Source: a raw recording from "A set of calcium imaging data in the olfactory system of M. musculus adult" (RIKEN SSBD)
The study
In vivo two-photon GCaMP imaging of sensory neurons, their axon terminals in glomeruli, and mitral/tufted cells in adult mice, comparing activity during nasal airflow (natural breathing, artificial sniffing or continuous flow) and during odors at several dilutions.

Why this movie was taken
It is one trial of a concentration series that includes acetophenone and guaiacol at several dilutions and blanks. Here the odor is acetophenone 1:900 (inferred from the file label), in a living, tracheotomized mouse with artificial sniffing, one cycle per 0.6 s (inferred). GCaMP3 reports calcium in mitral/tufted cells (dendrites in glomeruli, inferred). Both panels show the same 505 x 24 µm strip, 0.66 µm per pixel in the enlarged view. Top: fluorescence (gray). Bottom: dF/F against the mean of 48-53 s, blurred 4 µm: black no change, red +30%, yellow +80%, white +150% or more, blue -25%, cyan -50%. 198 frames, 0.111 s apart, each the mean of 3 scans, cover 48.0-69.8 s of a 73 s recording. Stimulus times are not recorded; odor onset near 55 s is inferred from other trials, offset is unknown. Motion and bleaching are uncorrected, so shifts of focus or position can mimic signal changes.

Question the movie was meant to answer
Does calcium in different parts of this strip change during the odor trial and, if so, where, when and in which direction?

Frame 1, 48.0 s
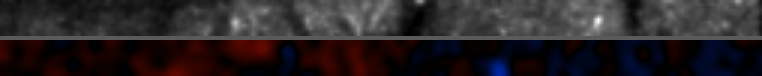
The strip probably crosses several glomeruli of the olfactory bulb, where mitral and tufted cells spread their apical dendritic tufts to collect input. Each glomerulus normally receives axons from sensory neurons expressing one odorant receptor; those axons release glutamate onto the tufts, and depolarisation lets calcium in, which GCaMP3 reports. Periglomerular and short-axon cells inhibit both the axon terminals and the tufts, so an odor can excite one glomerulus while suppressing its neighbour. Airflow alone can also drive this pathway, since many sensory neurons respond to mechanical pressure, so each artificial sniff may pace the tufts even in clean air. The trial asks how acetophenone adds to or subtracts from that rhythm.

For now the mitral/tufted dendrites are in their pre-odor state, with resting GCaMP3 fluorescence showing textured neuropil and a few brighter spots, perhaps thicker dendrites or cell bodies, divided by dark gaps that could be vessels or glomerular borders. Calcium lies slightly above the baseline mean in one half of the strip and slightly below it in much of the other, with one small, stronger dip. These weak differences could reflect sniff phase, spontaneous activity, noise or slight tissue movement; one frame cannot separate them, and no glomerulus is strongly active.

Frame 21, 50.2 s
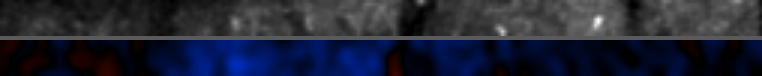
The mitral/tufted dendrites remain in their pre-odor state, and their signal rises and falls without a lasting change. Over the tufts before the main gap it peaks 5-10% above baseline at 48.8, 49.3 and 49.9 s, with lows of about 5% at 48.4, 49.0 and 49.6 s and a deeper one of about 10% by 50.2 s. These times keep the 0.6 s sniff cycle, so airflow is probably pacing the tufts through pressure-sensitive sensory axons; in other mice, nasal airflow supports part of the basal activity of glomeruli (PMC13116878). Tissue beyond the main gap swings much less, so the coupling differs between neighbouring zones.

A narrow rise sits along the gap's edge at the last low, where a slight displacement would show most, but the tissue barely moves with the sniff (under 0.1 µm), so sideways movement does not make the broad rhythm. The small dip noted at 48.0 s was probably a focus or position change, because a bright process gradually appears there. These swings set the size an odor response must exceed.

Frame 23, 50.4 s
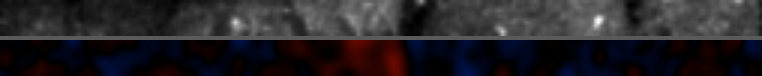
The mitral/tufted dendrites recover from the dip within about 0.2 s, still before the inferred odor onset. The fall weakens at 50.3 s, and by 50.4 s the tufts next to the main dark gap are already about 5% above baseline, up to 10% at the gap's edge, while those farther from the gap are only back to baseline and tissue across it stays slightly below.

The upswing comes about 0.5-0.6 s after the 49.9 s high, one sniff later. Airflow-driven sensory axons are therefore probably releasing glutamate onto these tufts again. The tufts near the gap may simply reach each sniff high a little earlier than their neighbours, as if airflow reached their sensory neurons sooner or drove them more directly; the rise is no larger than their earlier highs.

Movement could exaggerate the narrow edge of the gap, which was already raised during the dip, but a small sideways shift would not lift the whole patch.

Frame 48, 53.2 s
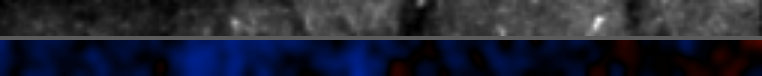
The mitral/tufted dendrites keep following the sniff around baseline before the inferred odor onset. Tufts before the main gap are lowest at 50.9, 51.4, 52.0, 52.6 and 53.2 s, 7-11% below baseline, and highest at 51.1, 51.7, 52.3 and 52.9 s, about 5-8% above. Evenly spaced lows and highs, 0.6 s apart, leave no need for a separate slow wave and fit airflow-paced glutamate release with each cycle.

The rhythm is strongest in the two zones before the gap, about three times weaker just across it and almost absent beyond the second gap. Such local differences are expected if receptor types differ in mechanical sensitivity. The patch that rose first at 50.4 s swings no more than its neighbour, so it is not especially airflow-coupled. A bright process beyond the gap varies by only about 1% with the sniff, which makes a shared focus change an unlikely main cause of the rhythm. No glomerulus holds a lasting response.

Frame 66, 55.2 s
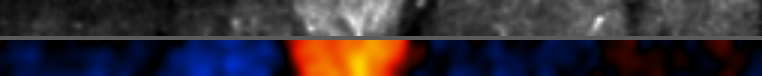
The mitral/tufted dendrites of one glomerulus have now been strongly excited, the first clear response of the trial. Between 55.0 and 55.2 s, calcium in the tufts bordering the main dark gap jumps from about 5% below baseline to about 50% above it, and to 70-75% at the brightest processes. The timing matches the inferred odor onset, so acetophenone probably reached sensory neurons whose axons converge here and release glutamate together. The active zone is about 65-70 µm wide, a typical glomerular size (median effective diameter 78 µm, PMC12686850), and stops sharply at the main gap and at a fainter dark seam opposite, which supports reading both as glomerular borders. Calcium peaks where bright processes converge, perhaps on a thick dendritic trunk.

Movement cannot easily explain this: the bright process beyond the gap keeps its shape and brightness, and the rise far exceeds the earlier sniff-paced swings. The neighbouring tufts across the seam sit perhaps 10-15% below baseline. Lateral inhibition could do that, but sniff-paced lows have been nearly as deep, so suppression is unproven.

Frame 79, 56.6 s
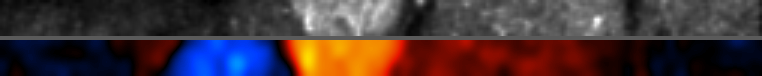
The mitral/tufted dendrites now give two opposite, lasting responses. In the excited glomerulus, calcium peaks about 60% above baseline at 55.3 s, 77% at 55.9 s and 79% at 56.4 s, and falls to about 35% at 55.5 s and 45% at 56.1 s. From the first odor sniff, then, the response follows the 0.6 s rhythm, as renewed glutamate release with each sniff would produce, and it builds over the first cycles. The high fills most of the tuft, so it is no longer limited to the converging processes.

Across the seam, the neighbouring zone falls to about 20-25% below baseline, near 30% in its core, mostly by 55.5 s, and stays there with its sniff rhythm almost gone. This supports the suppression I called unproven at 55.2 s: it outlasts a sniff and has glomerulus-like borders. Its decay, with a time constant near 0.45 s, fits GCaMP3 losing calcium once entry stops. Local interneurons could remove tonic and airflow-driven input, but in other mice suppressed mitral/tufted calcium usually accompanies reduced glutamate (PMC8059884), so acetophenone may lower sensory input here instead.

Beyond the main gap, tufts begin a weaker, later response, reaching 6% at 56.1 s and 13% at 56.6 s.

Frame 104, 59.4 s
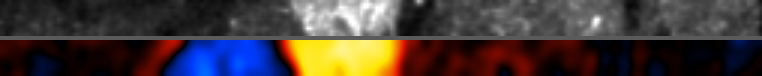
Acetophenone-driven excitation and suppression both persist, with little adaptation after about four seconds. The excited tufts respond to every sniff: calcium peaks about 85-97% above baseline at 57.1, 57.6, 58.2, 58.8 and 59.4 s, and falls to 55-62% at 57.3, 58.0, 58.5 and 59.2 s. Each sniff probably renews glutamate release, with GCaMP3 decaying only partly in between, so the swings ride on a lasting elevation. The highs grew until about 57.6 s and have since held steady.

The suppressed neighbour stays about 20-25% below baseline, near 30% in its core, with almost none of its pre-odor sniff rhythm, suggesting that both tonic and airflow-driven input are blocked or lost. Because the rhythm vanishes here while it continues next door, a sniff-locked focus change shared by the strip cannot be its source. A narrow rise on this zone's far edge could be weak excitation or displacement.

Beyond the main gap, tufts stay raised, peaking at 15-20%, with 25% in patches, at 57.2, 57.9, 58.4 and 59.0 s. Such persistence favours weak excitation. Each high comes about 0.2 s after the excited glomerulus's high, so these tufts follow a later sniff phase; tissue beyond the second gap stays near baseline.

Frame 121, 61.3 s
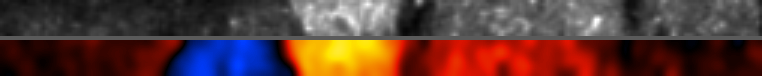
Each sniff probably renews glutamate release onto the excited glomerulus: calcium in its tufts peaks about 90% above baseline at 59.4 and 60.1 s, then 82% at 60.6 s and 79% at 61.2 s, and falls to 50-56% at 59.7, 60.3 and 61.0 s. The swings ride on lasting excitation, as expected if GCaMP3 decays only partly between sniffs. The shrinking highs suggest mild adaptation of the sensory axons, depletion of their transmitter or growing local inhibition.

Tufts beyond the main gap keep the same rhythm about 0.2 s, or a third of a sniff, behind, with highs of 13-15% at 59.6, 60.3 and 60.8 s. Part of the strip therefore reports the odor at a consistently later phase, through slower receptors, slower odor arrival or an inhibitory delay. By 61.3 s they climb to about 24%, with patches near 32%, across a broad zone, above any earlier high, just as the first glomerulus passes its own. This could be strengthening delayed excitation or a response to odor offset, whose time is unknown. Slight rises at both ends of the strip suggest that a shared change in airflow contributes. The suppressed neighbour eases only slightly, to just under 20% below baseline.

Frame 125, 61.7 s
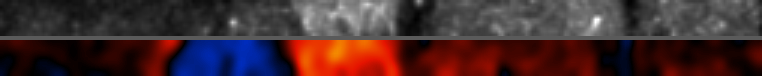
The excited glomerulus is losing calcium, and its drive from acetophenone may be starting to fade. Its tufts fall from about 70% above baseline at 61.3 s to about 37% at 61.5 s, then hold level to 61.7 s. That low is deeper than the earlier 50-60% lows and follows a lower high. Less glutamate release, through odor withdrawal or adaptation, could explain both, but one cycle is not enough to tell.

Tufts beyond the main gap peak at about 27%, with patches well above 30%, near 61.4 s, then drop to roughly 10% by 61.7 s. The high falls at their usual delay of about 0.2 s but is nearly twice their previous ones, and it ends within one sniff. A single enlarged response as the first glomerulus fades looks more like a transient at odor offset than growing excitation, perhaps because local inhibition drops first.

The suppressed neighbour has begun to ease, from about 20% below baseline to about 13% by 61.7 s, so its inhibition or loss of tonic input is weakening while excitation dips.

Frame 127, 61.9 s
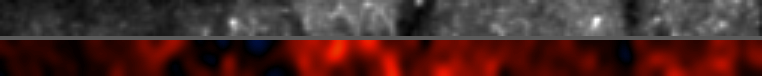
The network is leaving its odor-driven state: suppression lifts as excitation fades. Within about 0.2 s, calcium in the suppressed tufts climbs from about 13% below baseline to slightly above it, with only small pockets still below. The rise comes where the pre-odor sniff rhythm, carried forward, places this zone's next high, so it is probably the first airflow response to get through. Over the same interval the excited glomerulus falls from about 37% to 20% above baseline, across the time when its odor rhythm predicted another high, near 61.8 s. The level stretch up to 61.7 s was at most a remnant of a response. A missed sniff response favours acetophenone withdrawal over slow adaptation.

Release is fast because it requires calcium entry, which GCaMP3 reports faster than loss. Either inhibition drops as its odor drive ends, or tonic and airflow-driven glutamate return; rebound firing could add to this. Tissue beyond the second gap also rises by about 10%, joining the same sniff. Opposite changes in neighbours whose structures hold position are not readily explained by a uniform shift or displacement.

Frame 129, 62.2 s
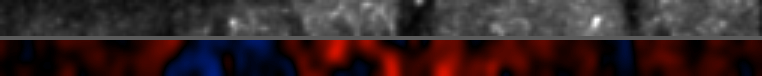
The excited mitral/tufted tufts keep losing calcium with no full sniff response, which strengthens the case that acetophenone drive is ending. Most of that glomerulus falls from about 20% to 5-10% above baseline, leaving 20-30% only along a few bright processes. Those may be thicker dendrites, which clear calcium more slowly, or simply the ones that started highest.

The suppressed neighbour holds just above baseline until 62.1 s, then slips to about 4% below by 62.2 s. That is as shallow as its ordinary sniff lows before the odor, so it looks like the falling phase of a normal airflow response and not returning suppression. Most of the odor-driven suppression has therefore gone within about half a second. Tissue beyond the second gap falls with it, from about 12% to 5% above baseline, as expected if both follow the same sniff.

Tufts beyond the main gap stay weakly raised, mostly in a patch near its edge, suggesting residual calcium or the small displacement of about 1 µm that has built up during the odor.

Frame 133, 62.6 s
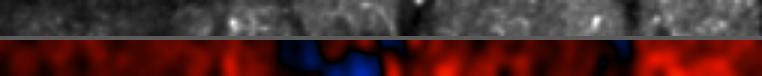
The odor-driven map is reversing, probably because tufts are returning to airflow drive after acetophenone. Calcium in the formerly suppressed neighbour sits about 5% below baseline until 62.3 s, then climbs to about 13% above by 62.5-62.6 s. That is 0.6 s after its previous upswing, which supports restored sniff responses; rebound firing could add to the size, since this high is above its pre-odor ones.

Tufts beyond the second gap, at baseline throughout the odor period, rise fastest, reaching about 22%, with 30% in patches, at 62.5 s. That is several times any swing they made before and larger than their 12-13% rise one sniff earlier, suggesting release from odor-evoked inhibition or an offset response. Weak rises elsewhere fit a shared airflow drive.

The excited glomerulus doesn't join: its tufts sink from about 10% above baseline to 2% below, with patches near 10% below. Lingering inhibition, adapted sensory neurons or depleted transmitter could explain this, but pre-odor lows were as deep, so a true undershoot is unproven.

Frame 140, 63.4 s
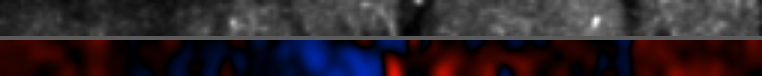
The glomerulus that acetophenone excited now sinks into a probable undershoot while its neighbours follow airflow again. Calcium in its tufts falls from about 2% below baseline to about 10% below nearly throughout by 63.3-63.4 s, with patches near 15%. This strengthens the undershoot I called unproven at 62.6 s: the fall lasts longer than a sniff, stops at the glomerulus's borders, and deepens while neighbours rise, unlike bleaching or shared airflow. Adapted sensory axons, depleted transmitter, lingering inhibition or afterhyperpolarisation could cause it. A steady narrow rise at the main gap's edge marks a sideways displacement of about 1 µm, which distorts that edge but is too small to lower the whole zone.

The formerly suppressed neighbour returns to baseline at 62.8 s, rises to about 14% above at 63.2 s, and is back near baseline by 63.4 s. With the 61.9 and 62.6 s highs, this 0.6 s rhythm suggests restored sniff-driven input more than a single rebound.

Tufts beyond the second gap make a smaller high of about 15% at 63.1 s and decay to about 6%, so their surge was transient.

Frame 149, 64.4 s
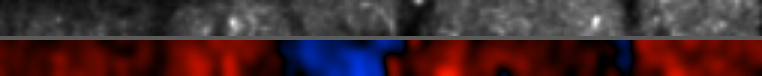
The neighbours have settled back into sniff-paced input, while the glomerulus that acetophenone excited stays in its undershoot. In the formerly suppressed tufts, calcium rises to about 15% above baseline, with patches near 25%, at 63.7 s, falls slightly below baseline by 64.1 s, and returns to a similar high by 64.4 s. These highs extend the 0.6 s rhythm seen since 61.9 s and match those at 62.6 and 63.2 s, so the recovery looks complete. Tufts beyond both gaps rise at the same times, suggesting a shared airflow drive. The falls, with a time constant of roughly half a second, are as fast as the decay at odor onset, so an ordinary pause in calcium entry explains them.

The undershooting tufts remain about 10-12% below baseline, near 20% in patches, through both highs, with only a faint ripple. After more than a second this is a sustained loss, strengthening the undershoot reading. A weak response to airflow fits adapted sensory axons, depleted transmitter or lingering inhibition, and afterhyperpolarisation could contribute; calcium alone can't separate them.

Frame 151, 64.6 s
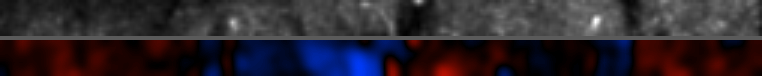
The tufts that follow airflow are in the falling phase of another sniff, while the glomerulus that acetophenone excited still hardly takes part. In the formerly suppressed neighbour, calcium drops from about 15% above baseline at 64.4 s to roughly 7% at 64.5 s and slightly below baseline by 64.6 s, starting nearest the shared seam. Tufts beyond both gaps fall together with it, to between baseline and 5% above, with small pockets below. This continues the 0.6 s rhythm, so it is probably a pause in airflow-driven glutamate release rather than returning suppression. The fall is about as fast as the tufts lost calcium when acetophenone first suppressed them, so GCaMP3 decay can account for it.

The undershooting tufts stay about 12-14% below baseline, with patches just over 20% below, barely changed while their neighbours swing. That keeps the loss local and sustained, with no recovery yet, but doesn't distinguish adapted input from lingering inhibition.

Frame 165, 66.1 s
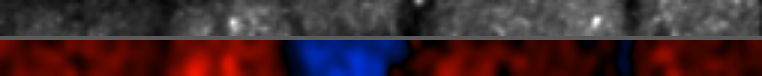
The tufts around the excited glomerulus keep following airflow, while its own tufts remain in undershoot about three seconds after it began. In the formerly suppressed neighbour, calcium is about 12% above baseline at 64.9 s, slightly below it at 65.3 s, about 13% above at 65.6 s, at baseline at 65.8 s, and about 16% above by 66.1 s, with patches near 27%. Tufts across both gaps swing with it but less. These times still fit 0.6 s sniffs, and the latest high is at least as strong as earlier ones, so no odor-evoked suppression is evident here.

The undershooting tufts stay about 11-15% below baseline, near 20% in patches, stopping at the seam. Their loss deepened until about 65 s and has since levelled, with a ripple of only a few percent. The narrow rise at the main gap's edge fades by 66.1 s, yet the broad loss persists, which favours a real, slow after-effect such as adapted input, lingering inhibition or afterhyperpolarisation over displacement; recovery is not yet clear.

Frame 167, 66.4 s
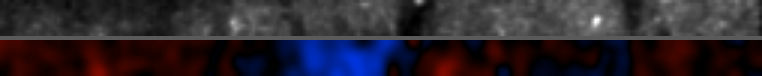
The tufts that follow airflow are again in the falling phase of a sniff, and the glomerulus that acetophenone excited shows no recovery. In the formerly suppressed neighbour, calcium drops from about 16% above baseline, with patches near 27%, to roughly 10% at 66.3 s and about baseline by 66.4 s, dipping slightly below nearest the seam. Tufts across both gaps sink with it but less. The low comes about 0.6 s after the one near 65.8 s, so a pause in airflow-driven glutamate release remains likelier than renewed suppression.

The undershooting tufts lie about 15-17% below baseline, with patches of 20-24%, slightly deeper than at 66.1 s. They dip as their neighbours fall, so they may still follow airflow faintly, with a ripple about a third of their pre-odor rhythm. That would fit input that is weakened rather than absent. The loss has now lasted about three seconds, well beyond GCaMP3 decay, which suits a slow after-effect.

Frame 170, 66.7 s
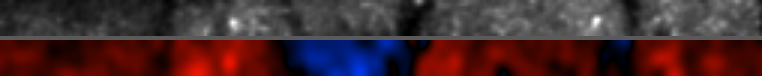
The tufts around the excited glomerulus take another sniff response, and it is at least as strong as earlier ones. The formerly suppressed neighbour is near baseline, with small pockets below, at 66.5 s. Its calcium then climbs to about 17% above baseline by 66.7 s, with patches near 28%, about 0.6 s after the 66.1 s high. Tufts beyond both gaps rise with it, to roughly 10%. Airflow-driven sensory axons are therefore probably releasing glutamate widely again, with no sign of inhibition left in the neighbour. Its processes brighten in place, which argues against sideways movement.

The glomerulus that acetophenone excited remains about 12-14% below baseline up to the seam. Its loss eased by a few percent at 66.5 s, just before its neighbours rose, the opposite of the slight deepening at 66.3-66.4 s. Its tufts may thus follow airflow faintly and a little earlier in the sniff, from a lowered level, as adapted input or lingering inhibition would allow. Recovery is still not evident.

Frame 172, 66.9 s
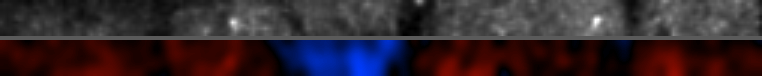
The tufts around the formerly excited glomerulus are entering another sniff's falling phase, while that glomerulus stays in its undershoot. In the formerly suppressed neighbour, calcium eases from about 17% above baseline, with patches near 28%, to roughly 7% by 66.9 s, with most of the loss in the last 0.1 s. Tufts beyond both gaps decline with it but less. This again comes about 0.2 s after a high, as if airflow-driven glutamate release pauses between sniffs.

The undershooting tufts deepen slightly, to about 15% below baseline with patches just over 20%, and the loss spreads perhaps 5-10 µm past the seam into the neighbour's edge. Falls began on that side at 64.6 and 66.4 s too. Lateral inhibition could reach these border tufts, but intermingled dendrites, blurred signal from the undershooting glomerulus or the neighbour's own sniff low would look the same. The deepening fits the faint following noted at 66.7 s, and recovery is still absent.

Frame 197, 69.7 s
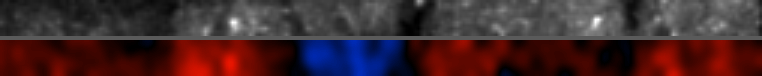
The glomerulus that acetophenone excited is still in undershoot more than six seconds after it began, while its neighbours keep following airflow. Its tufts have stayed about 11-17% below baseline, with patches near 20%, and show no trend toward recovery since about 65 s; the slightly shallower level at 69.7 s is one more crest of their faint ripple, like that at 67.8 s. Other tufts remain above baseline, so uniform bleaching cannot explain the loss. Adapted input, lingering inhibition and afterhyperpolarisation remain possible.

In the formerly suppressed neighbour, calcium peaks about 13% above baseline at 67.4, 67.9 and 68.5 s and 18-19% at 69.1 and 69.7 s, with patches near 27%, and falls to 0-5% below at the lows between most highs, such as 68.3 and 68.8 s. These times fit 0.6 s sniffs. Weaker swings across both gaps suggest shared airflow drive. The lows are brief, so they do not show renewed suppression.

The loss past the seam noted at 66.9 s withdraws at highs and returns by 68.8 s. It was therefore probably mixed signal or the neighbour's own low, rather than spreading inhibition.

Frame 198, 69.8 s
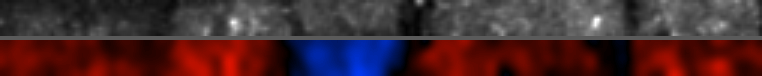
The neighbours are at a sniff high as the clip ends, while the glomerulus that acetophenone excited has already passed the crest of its faint ripple. Its tufts go from about 12% to about 15% below baseline, with patches of 20%. Processes there dim roughly in place, so a sideways shift explains this poorly. The easing at 69.7 s was therefore within ordinary fluctuation and not recovery.

The formerly suppressed neighbour holds about 17-18% above baseline, and tufts across the main gap are still rising slightly, to about 10%, with those across the second gap near 11-13%. Airflow-driven input probably still reaches them, so the undershoot remains local more than six seconds after it began. Its ripple turning down before the neighbours do suggests that the little input it follows arrives earlier in the sniff. Adapted sensory axons or lingering local inhibition fit best, with afterhyperpolarisation possible; calcium alone cannot choose. The recording runs to 73 s, so later recovery is simply not shown.

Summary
Mitral/tufted dendrites collect glutamate from sensory axons in glomeruli, and local interneurons can suppress them. GCaMP3 reports the resulting calcium. From 48.0 to 55.0 s, the dendrites of two neighbouring zones swung by 5-10% around baseline at 0.6 s intervals, probably paced by airflow; tissue beyond the gaps followed more weakly. By 55.2 s, near the inferred acetophenone onset, one glomerulus 65-70 µm wide rose about 50%. From the first odor sniff it swung at 0.6 s intervals, between lows of 35-60% and highs of 60-97%, so each sniff probably renewed its input. Its neighbour across a seam fell 20-25% by 55.5 s, lost its sniff rhythm and stayed low until about 61.6 s, while tufts beyond the main gap rose 13-19% about 0.2 s later in each sniff. From 61.5 to 62.6 s the map reversed, probably because odor ended, with brief extra responses beyond both gaps. The excited glomerulus lost its calcium, lay about 10% below baseline by 63.4 s and 11-17% below from 65 s to 69.8 s. The suppressed neighbour regained its sniff rhythm within one cycle, with highs of 12-19%.

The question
Yes, calcium changes differently along the strip. The movie answers where, when and in which direction clearly, but the cause only partly. Frames at 55.2-61.3 s show strong excitation in one glomerulus beside sustained suppression in its neighbour, with weak elevation beyond the main gap. Frames at 61.9-63.4 s show the reversal, and 63.4-69.8 s shows the lasting undershoot. Movement is a poor explanation: the tissue drifted about 1 µm, hardly moved with each sniff, and changed in opposite directions at glomerular borders. A blank trial of the series shows the same sniff rhythm but no excitation or undershoot, and only about 5% lower calcium in the neighbour and beyond the main gap during the stimulus period. Acetophenone at 1:300 and 1:2700 repeats the excitation, suppression and undershoot, so the odor very probably causes them. The percentages understate true changes because the detector offset was kept, and the exact offset time remains unrecorded.

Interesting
The excited glomerulus stayed 11-17% below baseline for over six seconds, with a sniff ripple about a third of its pre-odor size. This could reflect adapted sensory axons, depleted transmitter, lingering inhibition or afterhyperpolarisation. I am confident of the loss, but not its cause. Imaging axon terminals and tufts together, with longer recordings and local GABA blockers, would separate input from inhibition.

The suppressed neighbour lost nearly all of its airflow rhythm during odor and regained it at its normal sniff phase (61.9, 62.6 and 63.2 s). Its swings then were little larger than before; a raised mean, shared by other tufts and absent in this zone at 1:300, does not establish rebound. In other mice, suppressed mitral/tufted calcium usually accompanies less glutamate (PMC8059884), so reduced sensory input rivals lateral inhibition. I am confident of the lost rhythm. Glutamate imaging on these tufts would test its source.

From 56 to 61.4 s, tufts beyond the main gap followed the excited glomerulus by a steady 0.2 s, against less than 0.1 s before odor. The odor thus seems to shift sniff phase differently in different glomeruli, as a timing code would need. Confidence is good, since both other acetophenone dilutions show a similar lag; faster scanning with sniff pressure recording would fix its size.

